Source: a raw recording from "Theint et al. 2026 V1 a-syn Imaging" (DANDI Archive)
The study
Lewy body dementias involve alpha-synuclein aggregates in cortical neurons and impaired visual perception. The authors injected primary visual cortex (V1) of Thy1-jRGECO1a mice with alpha-synuclein pre-formed fibrils, which seed aggregates, or a control solution, and imaged the awake mice through a cranial window over the following months.

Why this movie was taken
It is one of many recordings made to compare spontaneous and visually evoked activity. Here the head-fixed mouse faces a black screen, 7 months after injection; the file does not say which injection it got. Two-photon imaging, upper layers of V1, depth not given. jRGECO1a brightens when neurons and their processes fire; it does not report aggregates. Left: fluorescence. Right: rise above baseline (dF/F, black 0%, white +60%) in the same field; faint flickering grain is photon noise. Baseline is each pixel's 30th percentile in this clip. Pixels 1.1 µm. 150 frames, 0 to 59.6 s, 0.4 s apart, each averaging 4 raw frames (10 Hz); excerpt of raw frames 2119-2718 of 3000. Frames were rigidly aligned; motion in depth remains and bleaching is uncorrected. Smoothing and averaging blur brief or small events. No stimulus is stated.

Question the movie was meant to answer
Which cells or processes change in brightness without a visual stimulus, how often, and are the changes isolated or shared across the field?

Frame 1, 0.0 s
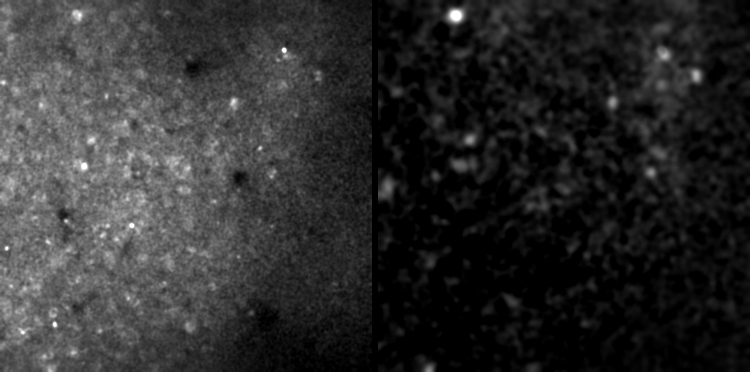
This is the upper cortex of an awake mouse's V1, where Thy1-driven jRGECO1a labels mainly excitatory pyramidal neurons. Spikes or strong synaptic input let calcium in, and the sensor brightens and then fades over hundreds of milliseconds as calcium is cleared, so single spikes are not resolved here. The diffuse glow is probably neuropil, the dense mesh of dendrites and axons, and the dark gaps are probably blood vessels, which lack sensor. The compact spots could be dendrites cut in cross-section or small slices of somata. Seeded alpha-synuclein aggregates could alter excitability or synapses, but they are invisible here and this animal's injection is unknown. The recording asks what the circuit does without a visual stimulus, when recurrent input and arousal can still drive firing.

At this moment activity is sparse. One compact structure near the field's edge is far above its baseline, a handful of others are moderately raised, several grouped on the dimmer side, and most of the neuropil is quiet. Several of the brightest puncta show no rise, so brightness alone does not mean firing; some may be sensor accumulated in lysosomes, known for jRGECO1a. One frame cannot tell whether these rises are beginning or decaying, or share a common input.

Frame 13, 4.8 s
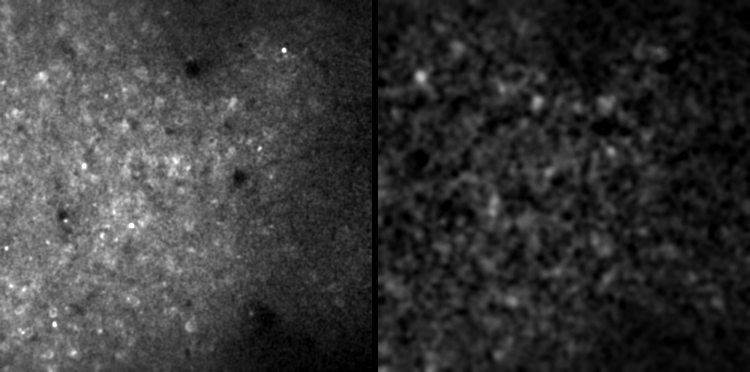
Firing stays sparse and passes from one small structure to another. The structure at the field's edge that led at the start is back near baseline by 0.8 s, and most of its moderately raised companions have faded by 1.6 s, so they were probably caught late in brief transients. Another structure near the opposite margin of the brighter tissue is active briefly at 1.2 s, then holds a strong signal from 2.4 to 2.8 s and a weaker one until 4.0 s, longer than one transient should last, so it probably fires repeatedly. Separate ones peak at 3.2 and 4.0 s. The one at 3.2 s looks ring-like and about cell-sized, which suggests a soma with a sensor-poor nucleus. These staggered peaks argue against one shared volley.

The neuropil differs. It is modestly raised across the field at 3.6 s, drops below baseline at 4.0 s and is about 8% up at 4.8 s, on the brighter and dimmer sides alike. The brightest puncta keep their brightness through this swing and the resting outlines do not change, so tissue shifting in depth is unlikely. Shared synaptic input, perhaps from an arousal change, is the simpler reading. A few spots stay dark as the neuropil brightens, as vessels or unresponsive structures would.

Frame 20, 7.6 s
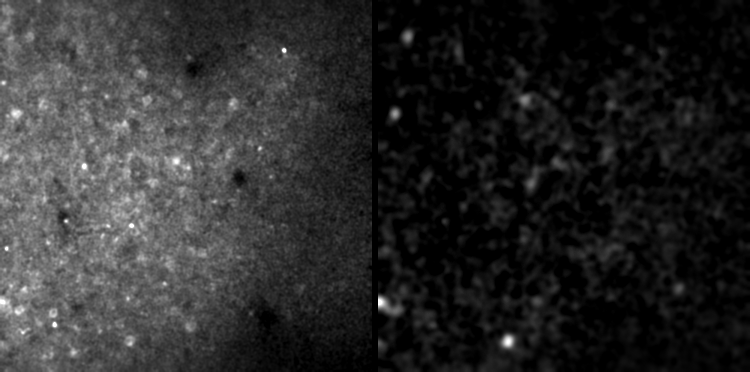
Individual neurons and processes still fire in small, mostly staggered events, but some now repeat or coincide. An elongated structure, perhaps a dendrite segment, brightens between 4.8 and 5.2 s and is mostly back down by 5.6 s. Another builds from 6.4 s, peaks at 6.8 s and is nearly gone by 7.2 s, while a roughly cell-sized spot among the central puncta is raised only at 6.8 s. One compact structure near a corner is active at 5.2 s, flickers weakly, then is strong again at 7.2 s together with another on the same side. Both stay raised at 7.6 s, so those two may share input, though one coincidence could be chance.

The neuropil is about 8% above baseline at 5.2 s, drops by 5.6 s, mostly on the dimmer side, partly recovers by 6.4 s and is near baseline by 7.6 s. Decay of a shared synaptic drive could explain this. At 7.6 s the brightest puncta hold their brightness, no vessel changes size beyond its usual frame-to-frame variation and the resting outlines match their neighbours, so the tissue has not visibly changed depth. The strong rises first seen then, at the field's edge and below, are therefore probably local firing; one was already weakly raised at 7.2 s.

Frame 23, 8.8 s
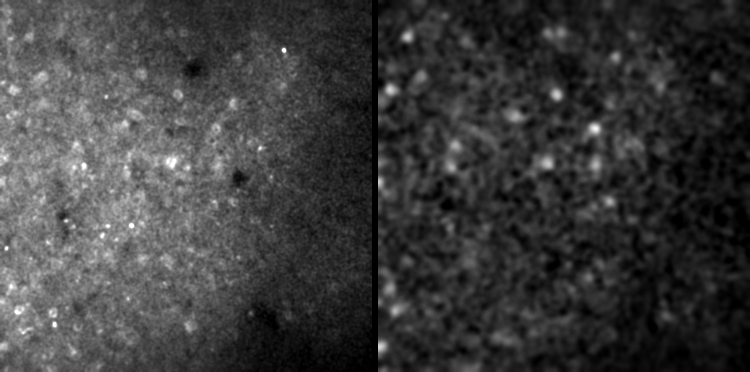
Activity becomes shared across the field again, and more strongly than at 4.8 to 5.2 s. The neuropil is near or below baseline at 8.0 s, especially on the dimmer side, begins to recover at 8.4 s and is about 10% up on both sides by 8.8 s. At least a dozen compact structures rise with it. One is already up at 8.4 s, while most brighten within the last 0.4 s. Several look ring-like, which suggests somata with sensor-poor nuclei. A common synaptic drive, perhaps from arousal or movement, could depolarise many neurons together and load their dendrites and axons with calcium.

Depth movement is an unlikely rival here, because the brightest puncta keep their brightness within a few per cent and the resting outlines do not change. The strong structure below, at 7.6 s, had fallen to less than half by 8.0 s, which suits this sensor: in the visual cortex of Thy1-jRGECO1a mice, signals halve in about 0.11 to 0.18 s [PMC6181368]. So it was probably a brief burst rather than a cell passing through focus.

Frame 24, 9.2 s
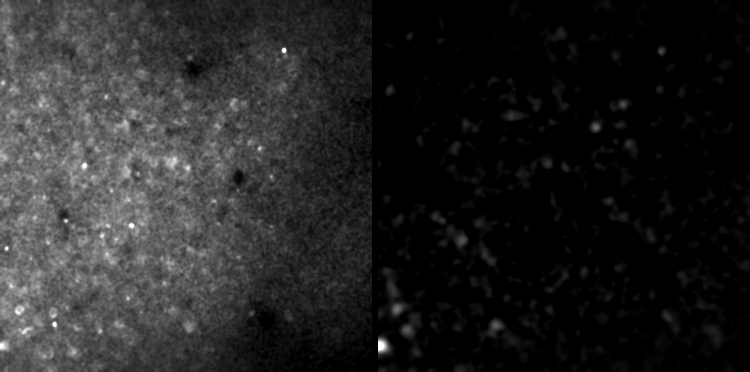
The shared drive ends and the circuit falls quiet within 0.4 s. The neuropil drops from about 10% above baseline to about 3% below it on both sides of the field, and the dozen or so compact structures keep a median of about 30% of their signal. This is what calcium clearance predicts: in this mouse line the sensor's signal halves in about 0.11 to 0.18 s [PMC6181368], and single structures elsewhere in this recording also keep only around 40% after 0.4 s. The brightest puncta keep their brightness and the resting outlines match the usual pattern, so the tissue has not visibly moved in depth. Ring-like somata fade because the cells have stopped firing. The 8.8 s event is therefore best read as a brief, shared activation, although what drove it is not visible.

A few structures go against the trend. One that was bright at 8.8 s stays slightly raised, as a decaying transient would. Another at the corner of the brighter tissue, already raised, becomes the strongest in the field, with weaker ones nearby. These are probably local firing with their own timing.

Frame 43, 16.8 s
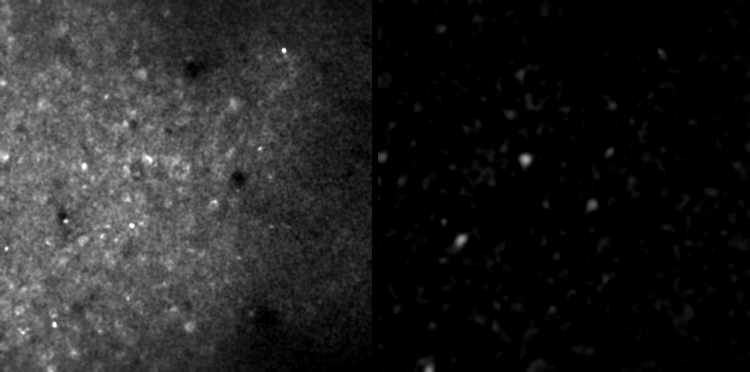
Individual structures keep firing in brief, scattered events while the neuropil rises again and then falls quiet. The corner structure that led at 9.2 s has lost half its signal by 9.6 s and is back near baseline by 10.4 s. Different compact structures stand out at 12.8 s and again at 15.6 s, and each has largely faded a second or so later. One cell-sized spot near the centre is moderately raised at 11.6 and 15.6 s but not between, so it probably responds repeatedly.

The neuropil recovers unevenly, with opposite parts of the field favoured at 10.4 and 11.6 s, which patchy synaptic input could explain. It is raised at 12.8 s, most strongly at 14.0 s, dips at 14.8 s and is nearly silent at 16.8 s. The brightest puncta and resting outlines stay constant, so these swings are probably calcium rather than moving tissue. At 16.8 s a few isolated structures remain raised. Two of them were already strong at 16.4 s, when the neuropil was still above baseline, so they are transients outlasting it: one is nearly unchanged, probably still firing, and the other has lost more than half. This is local firing without a shared volley.

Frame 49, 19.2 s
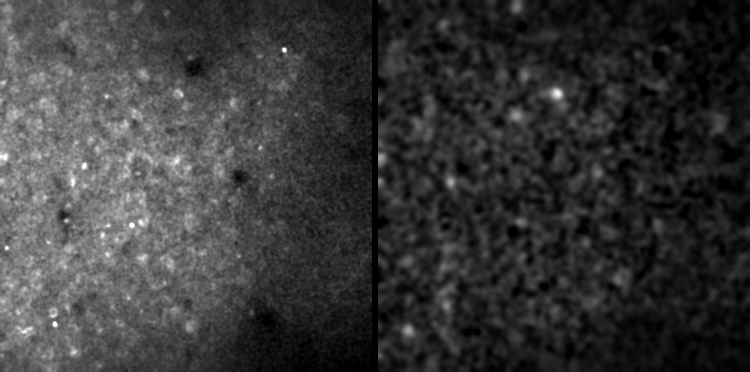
Firing moves between small groups of structures, and then a field-wide rise builds in two steps. The isolated structures active at 16.8 s are all near baseline by 17.2 s, as expected for jRGECO1a once firing stops.

At 17.6 s a row of close neighbours beside the central vessel brightens together and has nearly gone by 18.0 s. They could share local input or belong to one dendrite cut at several points. A structure near the lower corner fades more gradually, still detectable at 18.0 s.

The neuropil then sinks to about 7% below baseline at 18.4 s, when no structure stands out, the deepest lull so far. It rises on the brighter side at 18.8 s and reaches about 8% across the field by 19.2 s. One ring-like, probably somatic structure is already up at 18.8 s and then becomes the strongest, so it was probably firing. Few cells match it, so weak, widespread synaptic drive, loading dendrites and axons more than it makes somata spike, is plausible. The brightest puncta change little through the lull and the rise, which argues against a depth shift as the cause, although the tissue jitters sideways by less than 1 µm at 19.2 s.

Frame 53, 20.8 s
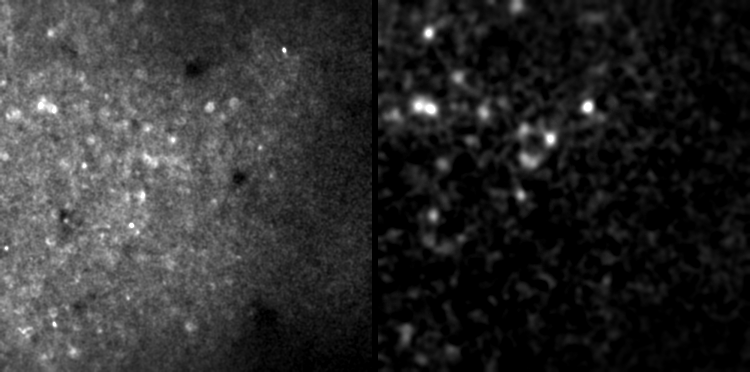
A group of neurons or processes now fires together, and it stands out as the neuropil falls quiet. The neuropil rise of 19.2 s has more than halved by 19.6 s, mostly in the lower half of the field. At 20.4 s several compact, roughly cell-sized structures brighten together, along with a neuropil rise of about 7%, strongest around them. By 20.8 s the neuropil is near baseline, yet the strongest structures stay raised, one neighbour has strengthened into a bright pair, and another farther up has strengthened too. Because the sensor would lose most of its signal within 0.4 s if firing stopped, this persistence suggests that these cells keep firing after the shared input has passed its peak.

The central arc of raised spots, about 35 µm across, is too wide for one soma, so it is probably several cells or processes. The steadiest puncta keep their brightness at 20.8 s, so a new focal plane is not needed to explain the group, although a slight shift is possible.

The ring-like structure at 19.2 s is gone by 19.6 s, which suits a brief burst.

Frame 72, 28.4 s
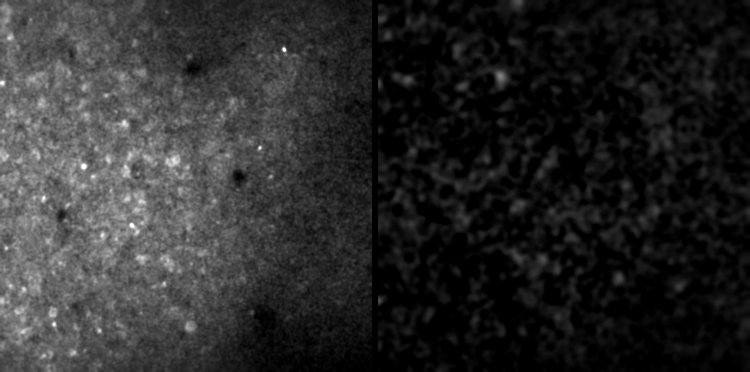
The circuit returns to scattered firing, and midway the tissue itself moves. Most of the 20.8 s group has faded by 22.0 s. One of its bright pair holds a strong signal until 21.6 s and then drops, which suggests repeated firing rather than slow clearance. Different structures take over: one beside a vessel and another below the central vessel at 22.0 s, one near the lower corner at 22.4 to 22.8 s, and one that builds from 23.6 s to a peak at 24.8 s and fades by 26.0 s.

Between 23.2 and 23.6 s the isolated bright punctum loses half its brightness, other steady puncta dim with it, and the dark gaps near the centre sharpen. The punctum needs about 2.5 s to recover and the resting outlines stay altered, so the tissue has settled at a slightly different depth. The neuropil low at 23.2 to 23.6 s is therefore hard to read. A probable soma lower in the field, mildly raised from 23.2 to 27.2 s, probably just sits better in focus.

A central ring-like cell is raised from 20.4 to 23.6 s, drops out as the tissue moves and returns weakly at 26.0 s. The neuropil recovers to a modest, widespread rise at 26.8 s, and by 28.4 s few structures are active.

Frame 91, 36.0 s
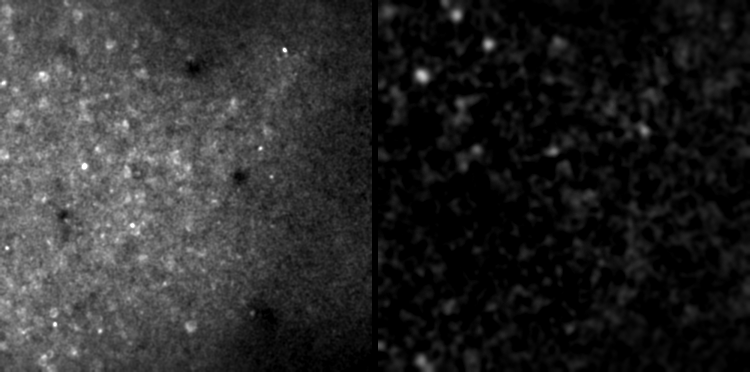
The circuit becomes more active again, with one long spell of shared activity before the neuropil falls quiet. A compact structure beside a vessel gives one of the clearest responses: it is strong from 30.8 to 32.4 s, drops to less than half by 32.8 s, partly recovers at 33.6 s, is weak by 34.8 s and gone by 36.0 s. The sensor clears much faster than this, so the uneven, long response suggests repeated bursts.

Other structures keep their own timing. Several active at 30.8 s have largely faded by 32.0 s. One on the brighter side is strong at 34.8 and 35.2 s, falls at 35.6 s and is strong again at 36.0 s. This overlapping turnover suggests mostly separate firing.

The neuropil is raised by about 7% at 29.2 s, and again from 33.6 to 35.2 s, when it stays 4 to 7% up and more structures stand out than before. Rises at several sites peak at different moments within this spell, so a sustained shared drive, perhaps a change in arousal, may be raising many cells' chance of firing. The brightest puncta stay steady here, which argues against a focus jump. By 36.0 s the neuropil is near baseline, while a few structures remain active.

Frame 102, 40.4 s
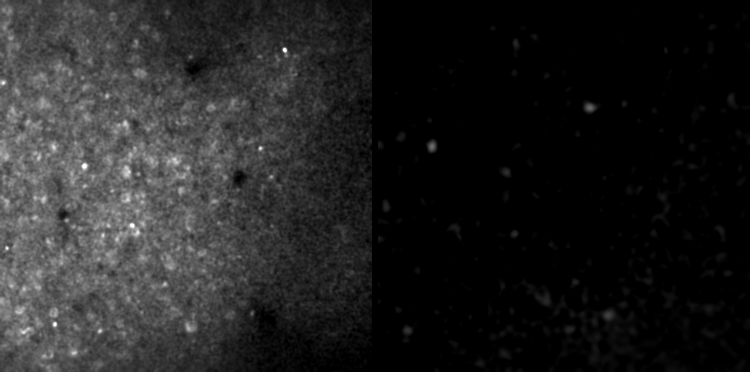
Neurons and processes on the brighter side become active in an overlapping cluster, then the field falls to its quietest state so far. The structures active at 36.0 s have mostly faded by 36.8 s. One beside a vessel then follows its own course: it is weak at 36.8 s, stronger at 37.6 s, peaks at 38.4 s, halves by 38.8 s and is gone by 39.2 s. Its stepwise rise in place suits several bursts, and its fall suits calcium clearance.

At 38.4 s several structures and the surrounding neuropil rise together, probably through partly shared input. Their timing then diverges: some fade by 38.8 s, one strong neighbour lasts from 38.4 to 39.2 s, and others lead at 39.2 and 39.6 s.

The neuropil then declines over three frames, from near baseline at 39.6 s to about 7% below it at 40.4 s, on both sides of the field. One structure strong at 39.6 s weakens at 40.0 s and is barely raised at 40.4 s, as a decaying transient would be. The brightest puncta keep their brightness and the resting outlines stay the same, so this looks like a real pause in synaptic and spiking activity rather than moving tissue; with little firing, the resting texture of cells and gaps simply shows more clearly.

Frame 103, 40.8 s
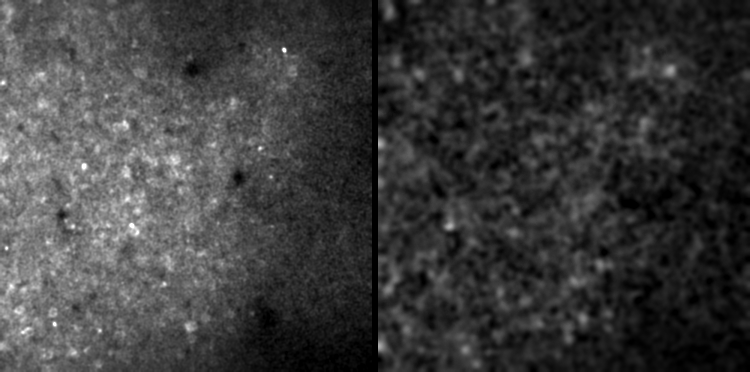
The neuropil rebounds from about 7% below baseline to about 10% above it within 0.4 s, over the brighter and dimmer sides alike, without many neurons responding strongly. A burst of widespread synaptic input, perhaps from arousal, could load dendrites and axons with calcium this quickly while pushing few somata to spike. The tissue does not appear to have moved: the brightest puncta change by less than a tenth, whereas they lost up to half in the shift at 23.6 s, and the resting outlines match those of the quiet frame before. The unchanged puncta also mean that the illumination did not brighten. So the low at 40.4 s and the rebound are best read as a lull and a shared activation. Fluctuations in neuropil that are coherent over at least 200 µm are known in mouse V1 [PMC5519560].

Two compact structures stand out, one beside a vessel on the brighter side and another near the isolated bright punctum, which also responded at 33.6 s. Both are probably firing on top of the shared rise. The strongest structures at 40.4 s no longer stand out.

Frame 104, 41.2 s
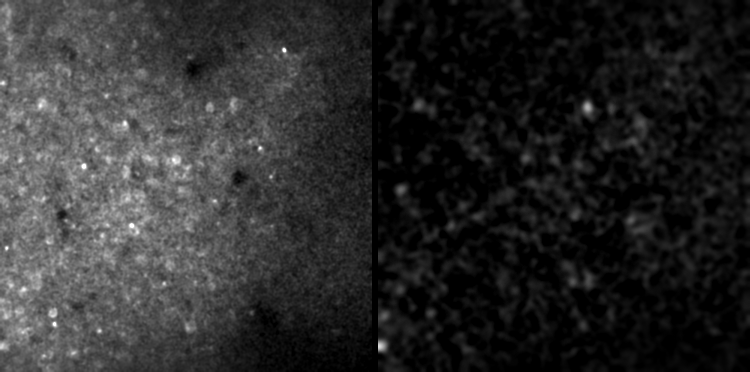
The shared activation is already fading: within 0.4 s the neuropil falls from about 10% above baseline to about 1% above it on the brighter side and a little higher on the dimmer side. Measured from the lull at 40.4 s, about half of the rise is left, which is no faster than calcium clearance in this mouse line, where signals halve in about 0.11 to 0.18 s [PMC6181368]. The two structures that stood out at 40.8 s, beside the left-hand vessel and near the isolated bright punctum, fade with it. The resting outlines and the brightest puncta are much as before, so the low-high-low sequence since 40.4 s is best explained by one brief synaptic drive rather than by tissue moving back and forth.

Two structures rise against this drop. A cell-sized one between the upper and central vessels is the same one that was strong at 39.6 and 40.0 s, so it is probably a neuron firing again on its own schedule. Another lies at the edge of the lower brighter corner, where a structure also fired at 8.8 to 9.2 s. Repeated rises at the same places favour real firing over cells entering focus.

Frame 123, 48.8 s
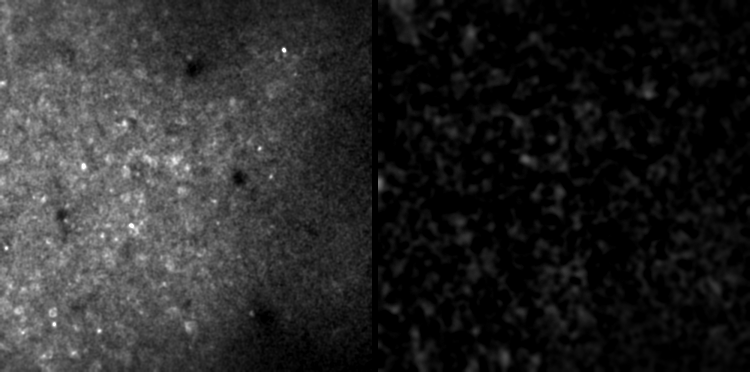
The circuit passes through its deepest quiet yet, a brief active spell and then a second deep lull before weak, scattered activity returns. At 42.4 s the neuropil is about 10% below baseline and no structure stands out. The vessels keep their size and the brightest puncta their brightness, so this is probably a real pause in synaptic input and firing.

By 43.6 s the neuropil is raised by about 5% across most of the field, with several compact structures standing out, including one of the central puncta. At 44.8 s the neuropil is lower and a different set leads. The strongest is ring-like in the fluorescence, probably a soma, and sits beside the cell noted at 41.2 s; the same site was active at 8.8 and 20.4 s. This turnover suggests partly shared drive with separate firing. The 41.2 s cell strengthens at 41.6 s, is gone by 42.0 s and is faintly raised at 43.6 s, as a neuron firing in short bouts would be.

One structure that was also strong at 41.6 s fires again at 46.0 and 46.4 s, and another on the brighter side stands out alone at 46.8 s. By 47.2 s the neuropil has sunk to about 9% below baseline, then recovers by 48.4 s. At 48.8 s nothing stands out strongly.

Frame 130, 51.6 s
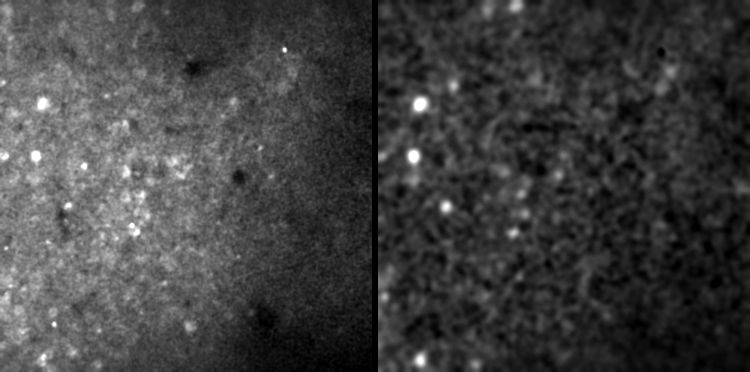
A strong, shared activation breaks the quiet. Before it, a few structures and the neuropil beside the central puncta rise modestly at 49.6 s. One structure below these puncta is clear at 49.6 s, keeps about a third of its signal at 50.0 s and is gone by 50.4 s, as a brief transient would be. The neuropil peaks weakly at 50.0 s and is near baseline at 50.8 s.

The neuropil lifts weakly at 51.2 s. By 51.6 s it is raised by about 11% across nearly the whole field, and several compact, roughly cell-sized structures on the brighter side become intensely bright, including one beside the left-hand vessel. None stood out 0.4 s earlier, but several lie where cells have fired before. Bursts of spikes on top of a common synaptic drive, perhaps from arousal or movement, would explain strong responses in a few neurons with weaker loading of the surrounding processes.

The tissue also moves a little: from 51.2 s the isolated bright punctum shifts by about 1 µm and dims by about a tenth, and the resting outlines change more than between most neighbouring frames. Movement may therefore shape some details, but it is far smaller than the shift at 23.6 s.

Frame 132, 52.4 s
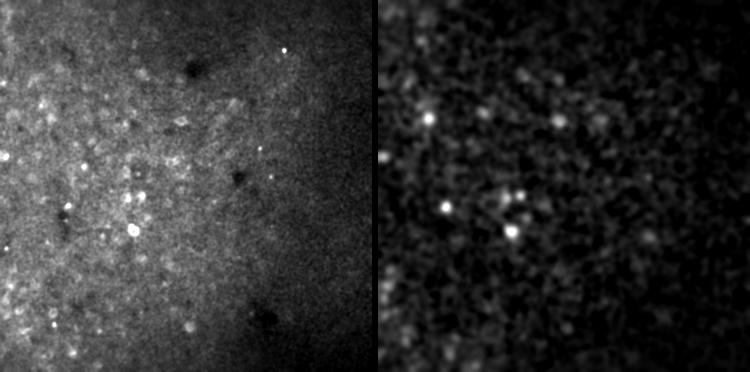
The shared activation fades within 0.8 s and leaves a small set of structures active, mostly near the central puncta. The two strongest structures of 51.6 s, both near the edge of the brighter tissue, keep roughly 40 to 60% of their signal at 52.0 s, as does the one in the lower corner. That is ordinary decay for this sensor, and both edge sites have fired at other times, so they were probably real bursts. The slight movement that began at 51.2 s has not fully reversed: the steady puncta are still dimmed by less than a tenth, so it may have altered the details.

The structure beside the left-hand vessel stays equally strong for three frames, which needs continued firing, because calcium would otherwise have largely cleared. The lower central punctum strengthens to 52.0 s and stays intense, and two neighbours above it are also bright at 52.4 s, perhaps through shared local input. Another structure on the brighter side leads with them. By then the neuropil is near baseline over the dimmer side and still modestly raised on the brighter side. A ring-like cell below the upper vessel is newly raised; it also responded at 3.2 s, so firing is a better reading than a cell newly brought into focus.

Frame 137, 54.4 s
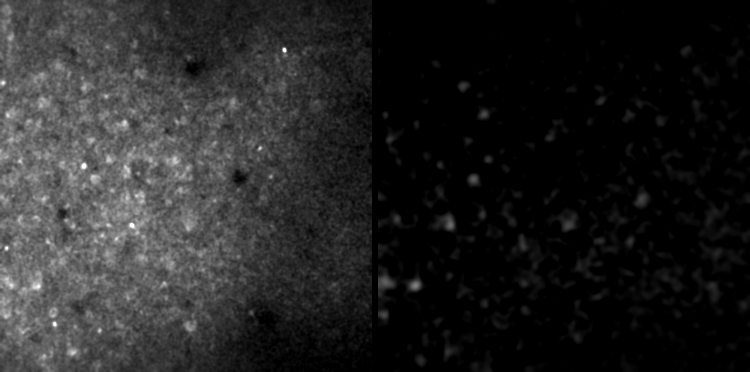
Firing passes between neighbouring structures around the central puncta, then the field falls into another deep quiet. The lower central punctum stays strong to 53.2 s and is much weaker at 53.6 s. A cell-sized neighbour above it starts at 52.8 s, becomes intense at 53.2 s, is weaker by 53.6 s and nearly gone at 54.0 s. This stepwise rise and fall in place suits a burst of spikes, probably in a soma, and its fall is no faster than calcium clearance in this mouse line.

The neuropil reaches about 10% above baseline at 53.2 s and is still raised at 53.6 s, mainly on the brighter side, perhaps by shared input, with many structures active. It then drops below baseline nearly everywhere by 54.0 s and stays there. The brightest puncta regain their full brightness by 54.0 s and the resting outlines return to their usual pattern after the small displacement of 51.2 s, so this silence is probably a real end of activity rather than a change of depth.

The structure beside the left-hand vessel falls by half at 52.8 s, is strong again at 53.2 and 53.6 s and drops at 54.0 s, so it was firing in repeated bursts rather than clearing calcium slowly.

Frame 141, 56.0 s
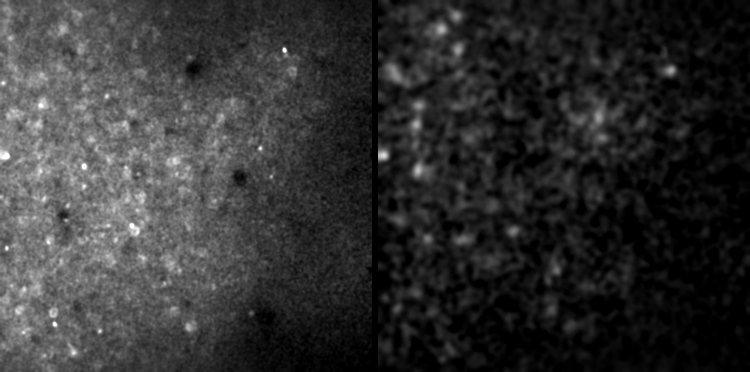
The circuit falls to near-silence again, then rebuilds to a widespread rise. At 54.8 s almost all neuropil and structures lie below baseline, by about 7%, a deep lull though shallower than at 42.4 and 47.2 s. A compact, probably somatic structure near the lower corner then becomes strong at 55.2 s, perhaps from a burst, but loses more than half of its signal by 55.6 s, as calcium clears. A small group farther up is weakly raised with it, and another structure on the brighter side stands out at 55.6 s.

The neuropil returns to baseline at 55.6 s and is raised over most of the brighter side by 56.0 s, with different structures leading: several toward the edge, a patch between the upper and central vessels, and one below the isolated punctum. Shared synaptic drive, perhaps from arousal, could load many processes while a few cells fire.

The brightest puncta keep their brightness and the resting outlines their pattern, so moving tissue is an unlikely cause of the lull or the recovery. The structures leading at the edge and below the isolated punctum have responded before at the same places, which also favours firing.

